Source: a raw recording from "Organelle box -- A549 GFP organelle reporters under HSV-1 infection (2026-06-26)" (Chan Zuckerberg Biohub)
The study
Live A549 human lung adenocarcinoma cells, each well carrying one GFP-tagged organelle marker, are left uninfected or given mCherry-tagged herpes simplex virus 1 (HSV-1) at MOI 3 and filmed on a spinning-disk confocal.

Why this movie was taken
It is one field of the uninfected control well A3, for comparison with infected wells B3 and C3 carrying the same marker. Nobody chose it for what it shows. Top left: GFP-tagged SLC3A2, a plasma membrane marker, as a maximum projection that may not span the cells' whole depth. Top right: label-free phase reconstructed from brightfield, one plane. Bottom left: the virus's mCherry channel, one plane; no virus was added to this well. Bottom right: Hoechst (DNA), one plane. There are 7 frames, 3 h apart, from 0 to 18 h after virus was added to the infected wells; 0.352 µm per pixel. Cells can move, divide or detach unseen between frames. Fluorescence is shown with gamma 0.7 at fixed contrast, so the brightest parts can saturate; bleaching, drift and focus are not corrected. Fields of one well may overlap and are not independent replicates.

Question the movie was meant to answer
Without virus, what do the cells, their SLC3A2 signal and their nuclei look like over 18 h, and does anything change?

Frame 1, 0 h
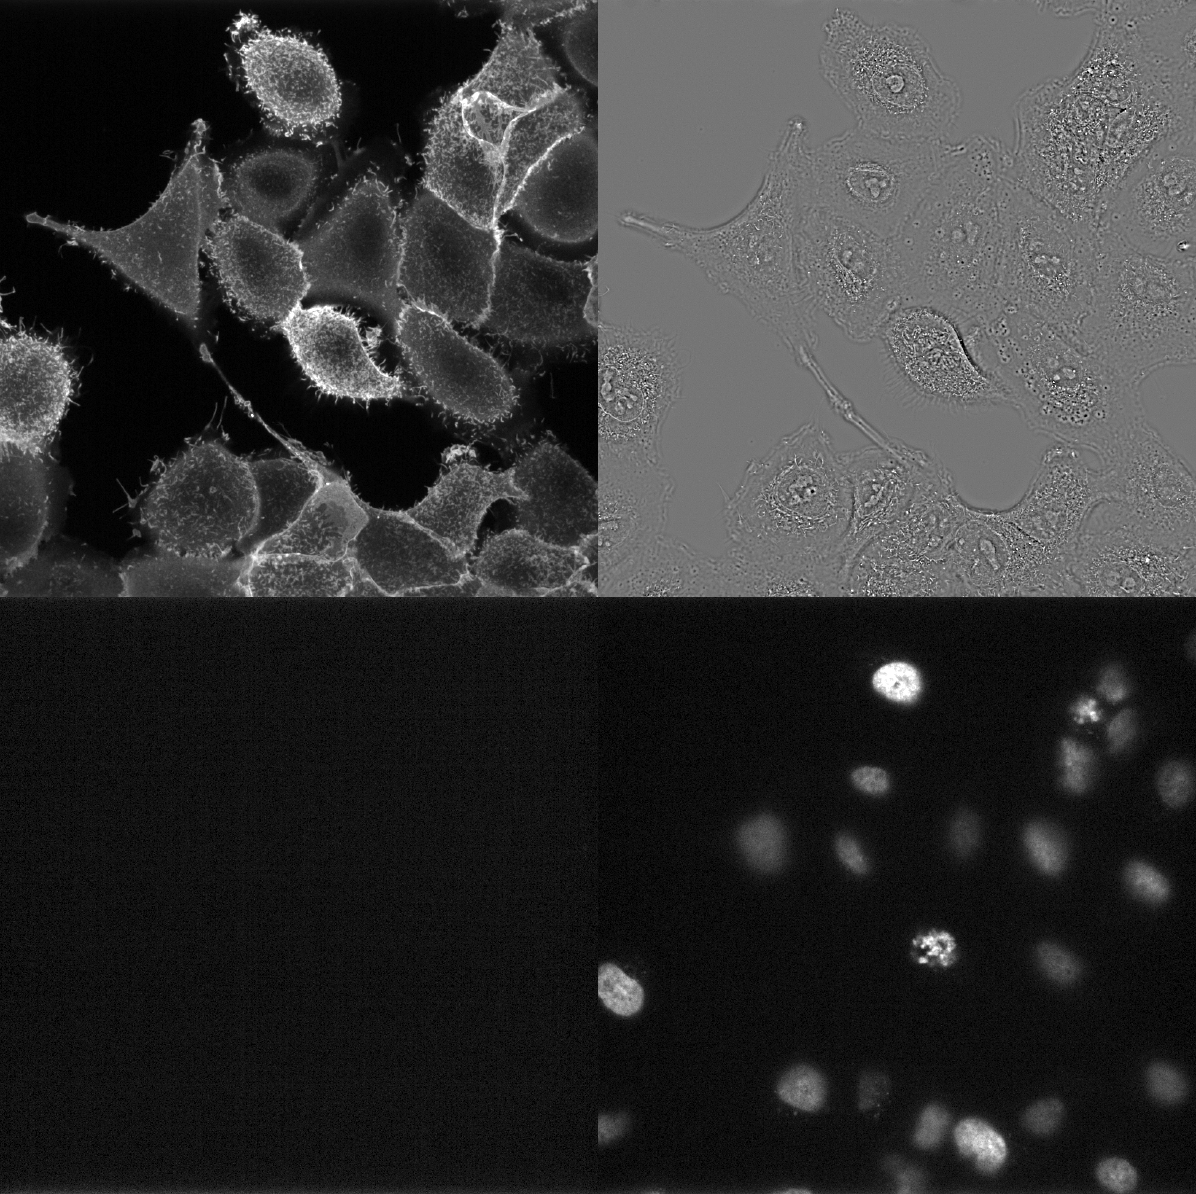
These are A549 cells, a lung adenocarcinoma line, growing as loose islands with open substrate between them; about 37% of the field is still bare. SLC3A2 (CD98hc) is a single-pass glycoprotein that, in other work, carries light chains such as LAT1 to the surface for amino acid exchange and also binds β1-integrins (PMC10562705), so its signal traces the plasma membrane. With no virus added, this well shows how membrane and nuclei behave from growth, migration, imaging and dye alone; HSV-1 effects must exceed that baseline.

At the start, the cells are well spread and most look healthy. SLC3A2 outlines short microvillus-like projections over their surfaces and finer spikes at free edges, and is strong at contacts, where two membranes meet or overlap. Its level varies widely between neighbours, probably from unequal expression and cell height. A triangular cell extends long processes. A separate thin strand rises from a broad base on a lower-island cell and ends in a small knob near the triangular cell, so it is most likely the lower cell's own process.

Most nuclei are smooth ovals, consistent with interphase, and phase shows nucleoli. The bright, tapered cell in mid-field and one in the upper-right cluster instead have DNA in bright clumps. That could be early mitotic condensation or apoptotic chromatin; a multilobed nucleus is also possible for the second. The mCherry channel shows only background, as expected without virus.

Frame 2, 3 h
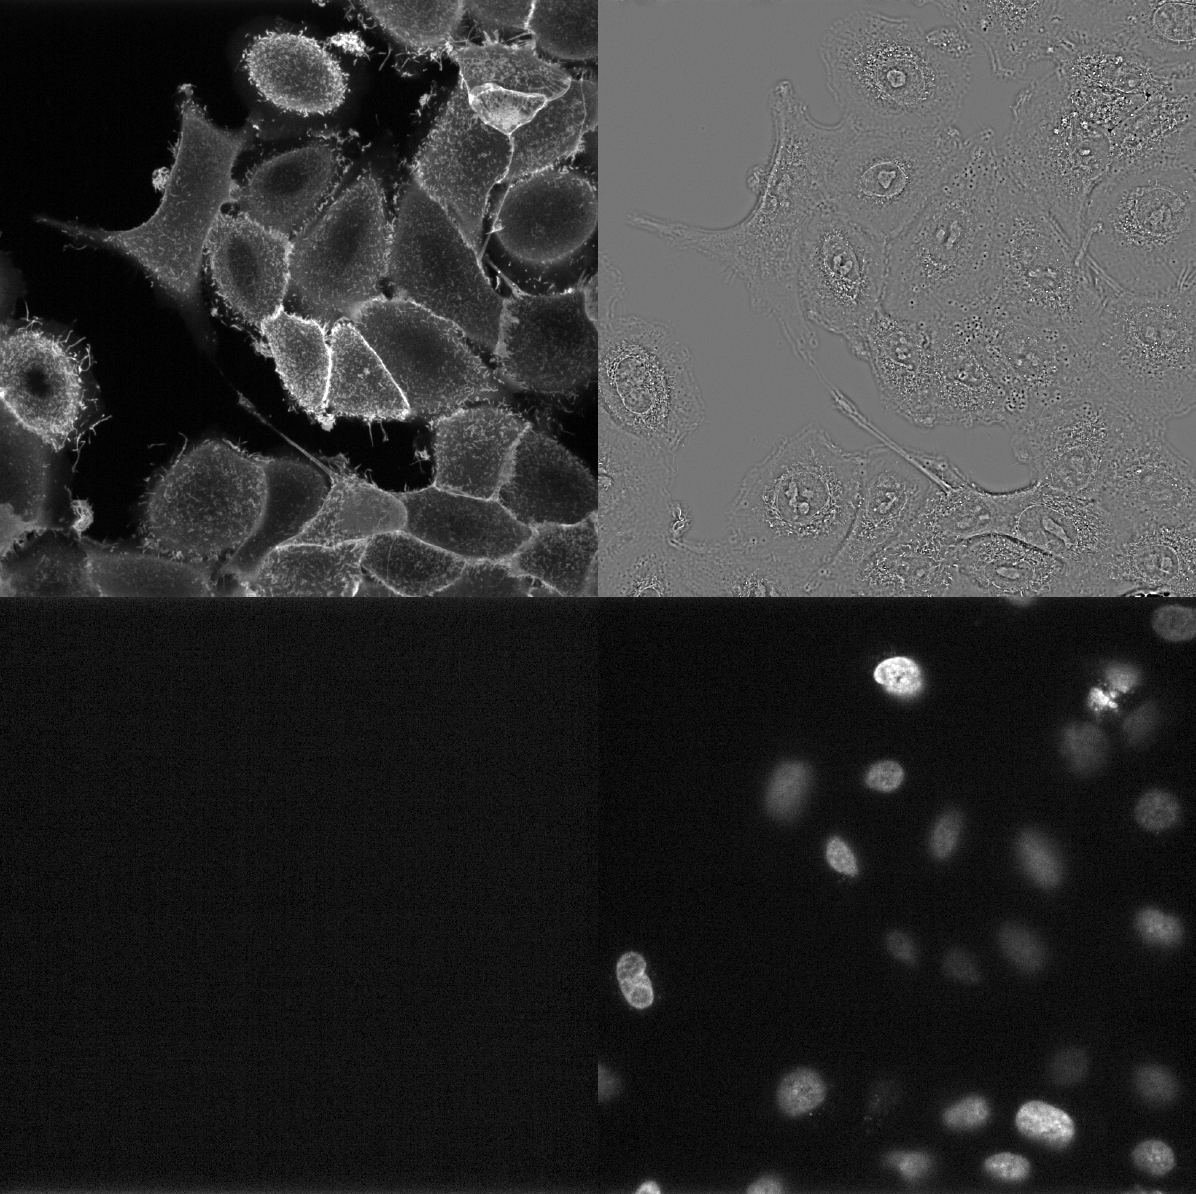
The bright, tapered cell in mid-field has almost certainly divided. Two smaller cells with the same strong SLC3A2 signal now sit in its place, pressed along a straight shared border, each with a small, dim nucleus where one set of bright clumps had been. The earlier clumps there were therefore probably mitotic condensation. Metaphase, anaphase and cleavage fell between frames, but 3 h is enough for the daughters to decondense their chromatin and respread.

The clumped DNA in the upper-right cluster has not divided. It lies inside a small, SLC3A2-rimmed cell wedged among neighbours, and its bright area is larger than at 0 h, though focus contributes. Without a plate or daughters, a dying cell or a multilobed nucleus fits better than ordinary mitosis; a stalled mitosis is not excluded.

The island is also tightening: a neighbour has shifted against the daughters and spread, and contacts elsewhere have straightened. The strand has thinned and dimmed but still joins the lower-island cell at its base, as expected of that cell's process. At the left edge, one nucleus is now deeply bilobed within a single envelope outline in phase, which favours folding over two overlapping nuclei. mCherry remains at background.

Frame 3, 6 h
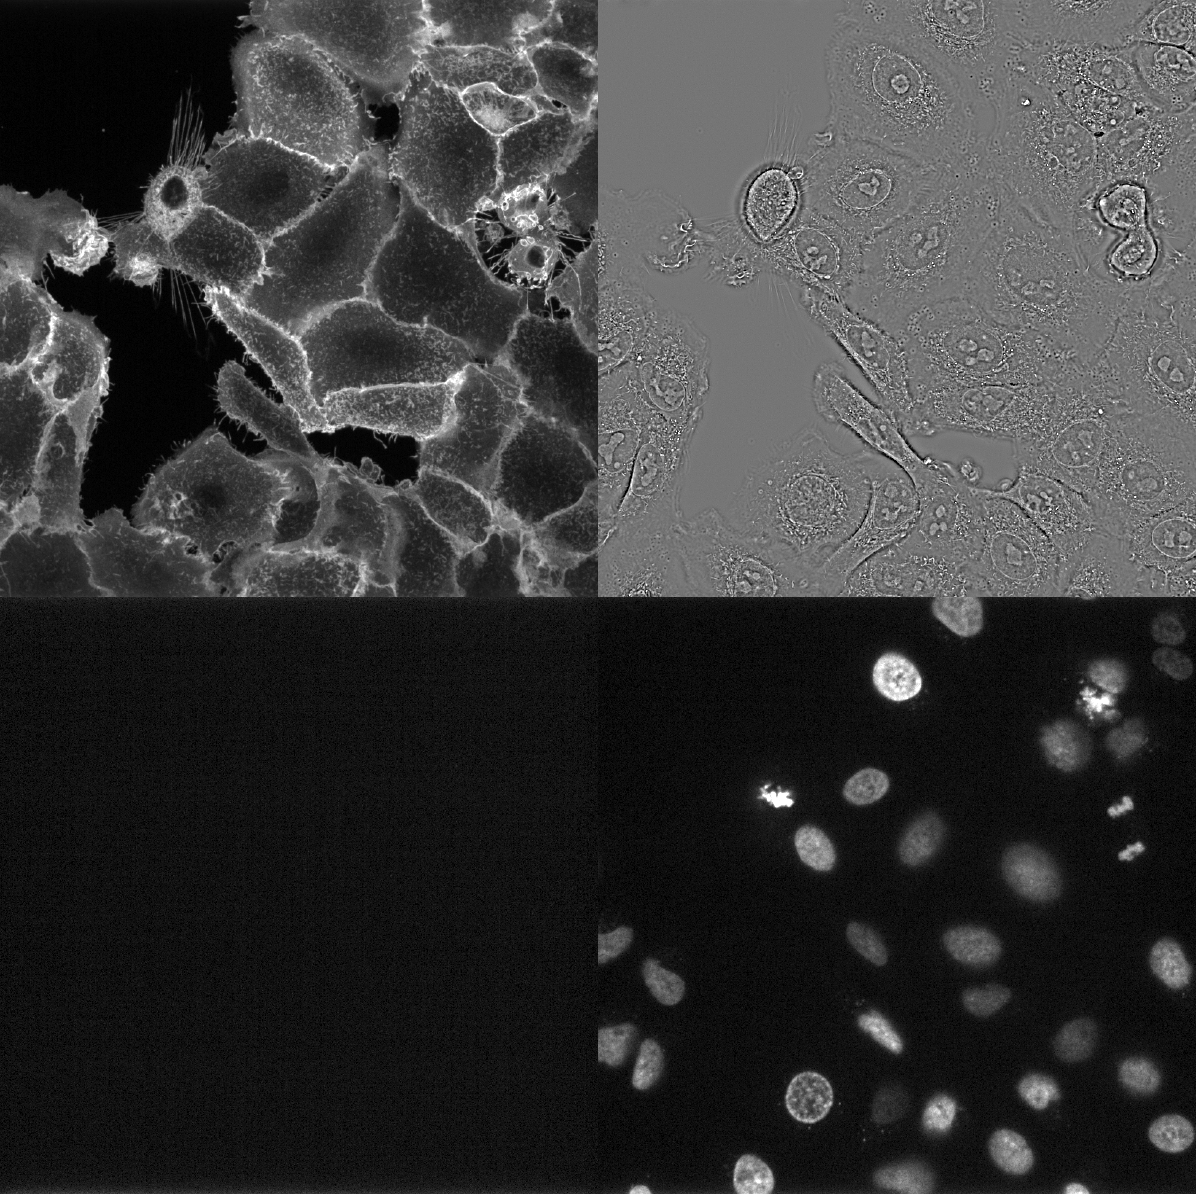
Two more cells are in mitosis, so this uninfected population is still cycling. The triangular cell has almost certainly rounded up: condensed chromosomes form one compact, irregular mass (prometaphase or metaphase), and long SLC3A2-positive fibres, probably retraction fibres, mark its former spread area. Near the right edge, a previously spread cell is in late anaphase or telophase, with two chromatin bars about 17 µm apart in a waisted pair of rounded, blebbing lobes. Spikes and bright membrane around both probably reflect surface folding and rounding, not more SLC3A2.

Two divisions have probably also been completed unseen. In the upper-right corner, two nuclei facing each other across a new SLC3A2 border replace one large nucleus. In the lower island, a very bright nucleus of about 240 µm² has gone and two bright nuclei of about 130 µm² lie on either side of its place. A third lower-island nucleus has become larger, round and coarsely speckled with a bright rim, which suggests G2 or early condensation.

The earlier daughters have elongated and now touch only at their tips. Islands are spreading and joining, and cells with ruffled edges narrow the gap at left. A spindle-shaped cell now lies along the strand's path, so the strand was probably its leading process.

The clumped upper-right DNA is more widely scattered, again without mitotic rounding, which fits death or a multilobed nucleus. mCherry stays at background.

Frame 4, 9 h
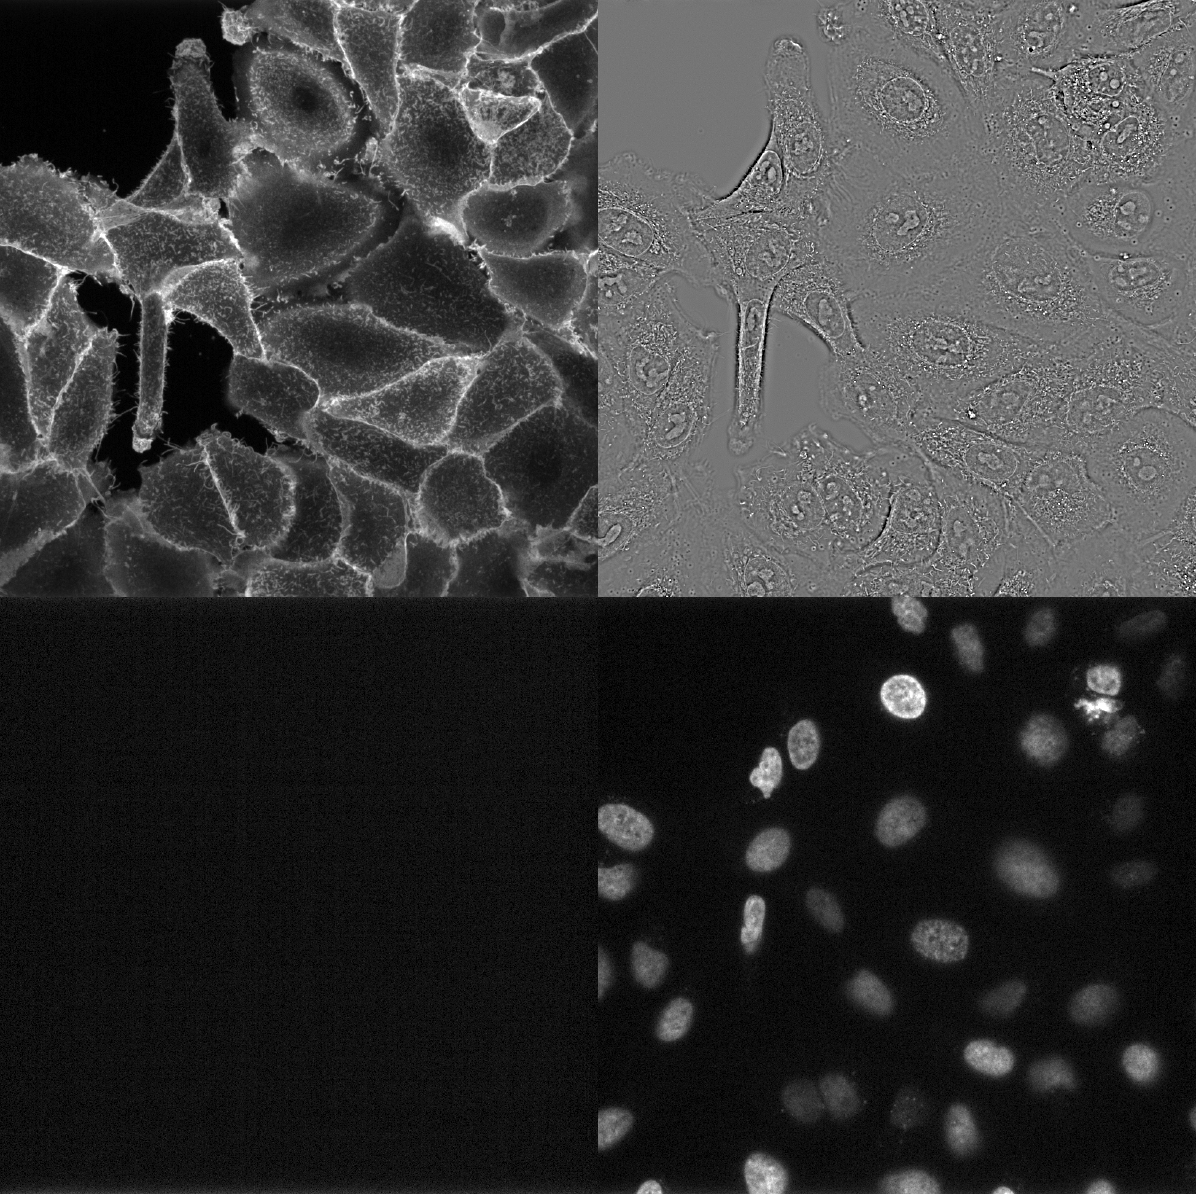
The uninfected population has completed another round of divisions, and no clear mitotic figure remains. Near the right edge, the late-anaphase/telophase pair has respread into two flat cells with small, dim, decondensed nuclei. In the lower island, the cell with a large, round, coarsely speckled nucleus has almost certainly divided too: two dim nuclei now flank a straight, SLC3A2-rich border. That speckling was probably early chromosome condensation. The rounded mitotic cell has also gone, presumably divided. Its daughters may include a small triangular cell with a lobed nucleus and a rod-shaped cell reaching into the gap, but fast movement between frames makes their identities uncertain.

The left and main islands now meet through a bridge of cells, so spreading and migration are enclosing the gap. Within the main island, some cells have thin, dim margins, probably flat lamellae or loosened contacts.

The fragmented upper-right DNA persists without producing daughter nuclei, further favouring death. mCherry remains at background.

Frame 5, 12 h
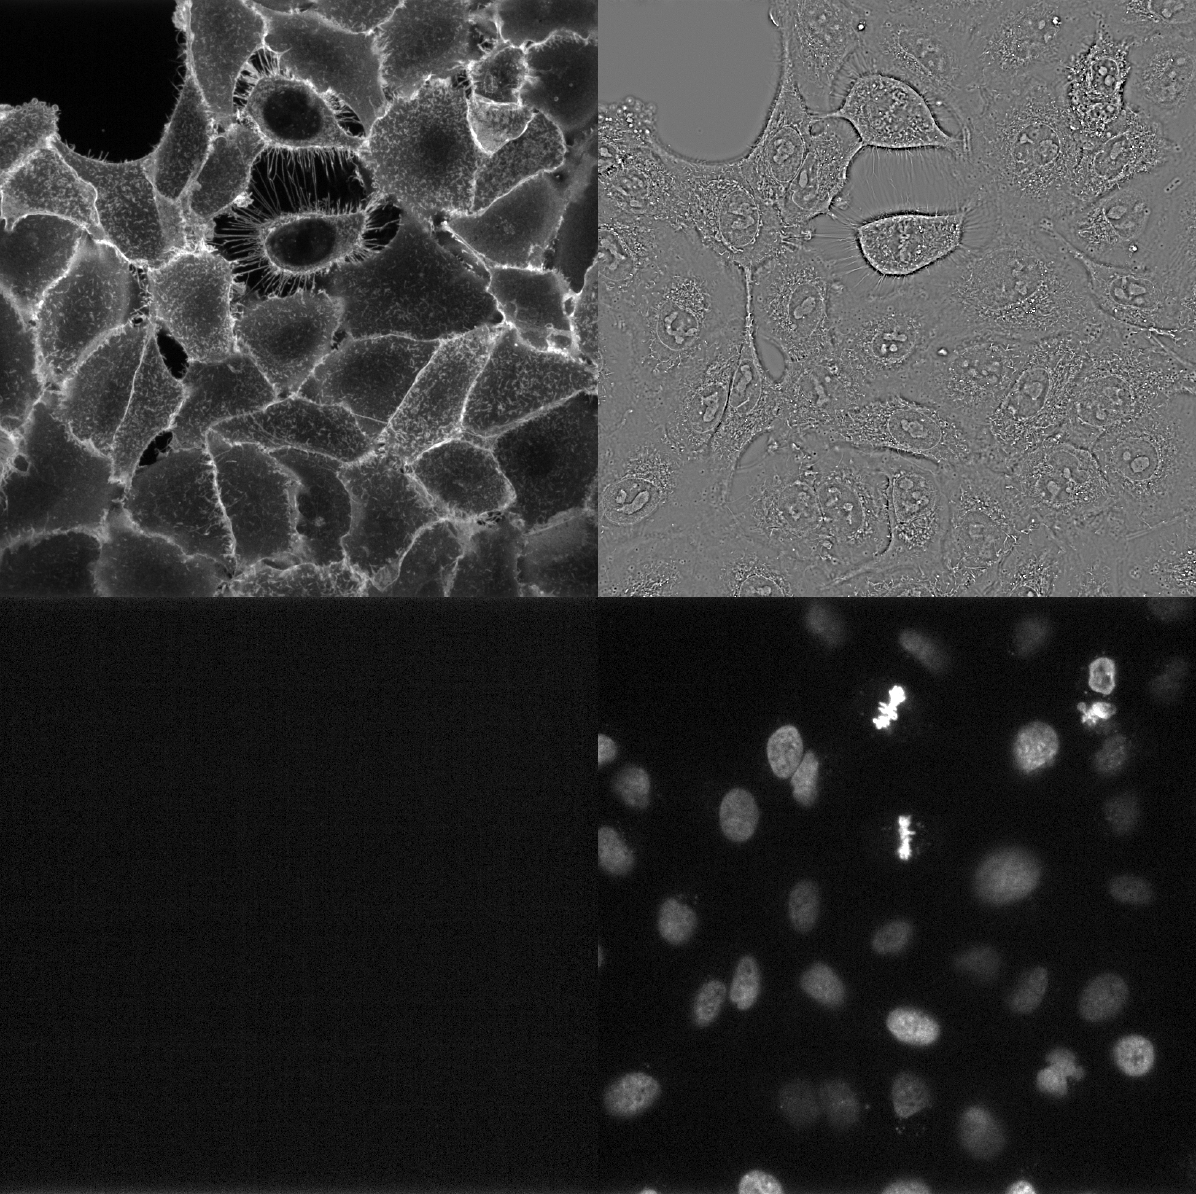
Two neighbouring cells have entered mitosis, so cycling continues as the layer closes. Both were spread at 9 h, the upper one with a bright, coarsely textured nucleus that fits early condensation or G2. The lower cell now has a narrow edge-on metaphase plate; the upper has a more irregular plate, in late prometaphase or metaphase. Both cell bodies have withdrawn and probably thickened, leaving dense SLC3A2-positive retraction fibres that probably remain anchored to substrate or neighbours. Their dark centres probably reflect rounded tops lying outside the projection, not loss of SLC3A2. The dim margins around these cells at 9 h were continuous thin membrane, and the upper cell had a similar margin at 3 h, long before mitosis, so they were more likely flat lamellae than the start of rounding.

The enclosed gap has shrunk to slits as surrounding cells spread, and the rod-shaped cell has probably broadened among them. A lower-right nucleus that was notched at 9 h is now strongly lobed, so altered nuclear shape is not specific to infection. In the upper-right cluster, the DNA fragments persist beside a rim-bright nucleus in a contracted, granular cell. That nucleus keeps two clear nucleoli in phase, so contraction or stress is likelier than death. mCherry remains at background.

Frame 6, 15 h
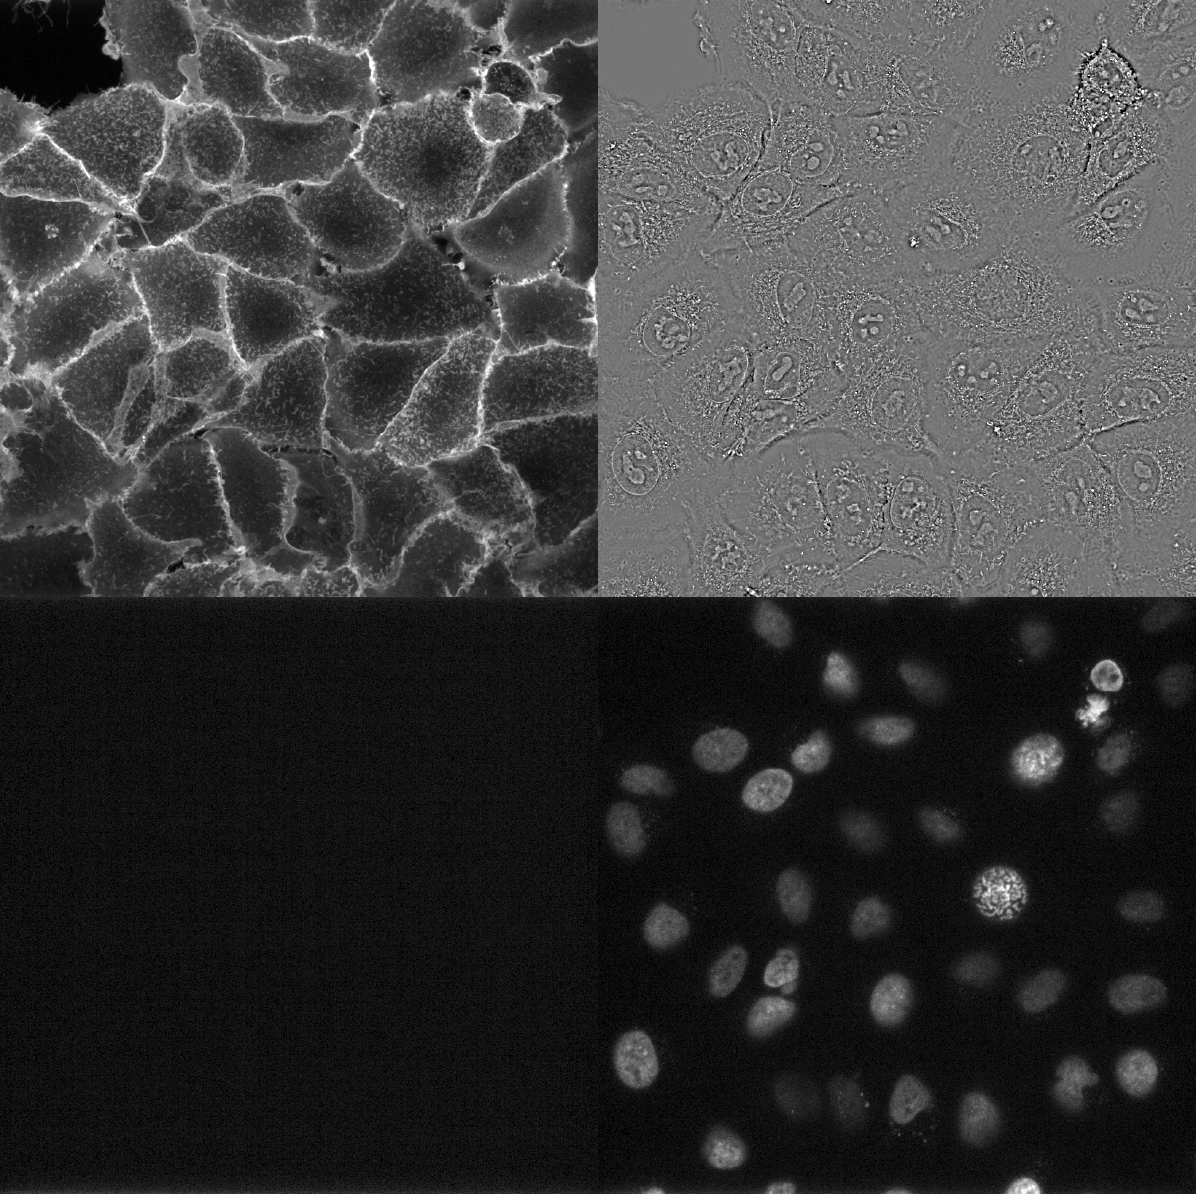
Both mitotic cells have almost certainly divided, and the layer has closed over the ground they vacated. Where the lower cell's narrow plate stood, two dim, decondensed nuclei lie on opposite sides of the plate's long axis, in respread cells, as expected for chromosomes pulled perpendicular to the plate. The upper cell's daughters are less certain because neighbouring nuclei also moved. The retraction fibres have disappeared into continuous SLC3A2-rich contacts; in other work, daughters respread along such fibres to reoccupy their mother's footprint (PMC7614879).

The next division is starting: the large nucleus below now holds thread-like condensed chromatin, a clear prophase, while its cell remains flat and in contact with neighbours. Condensation here therefore precedes visible rounding.

The slits have mostly closed, with broad bright bands suggesting overlapping lamellae, and the upper-left open substrate has shrunk, so cells now cover about 97% of the field. The lower-right lobed nucleus persists, so its shape was not transient. The upper-right fragments also persist, and their cell has become smaller and rounder in outline. The contracted, granular neighbour keeps a smooth, rim-bright nucleus with nucleoli, so it looks compacted or stressed rather than clearly dying. mCherry remains at background.

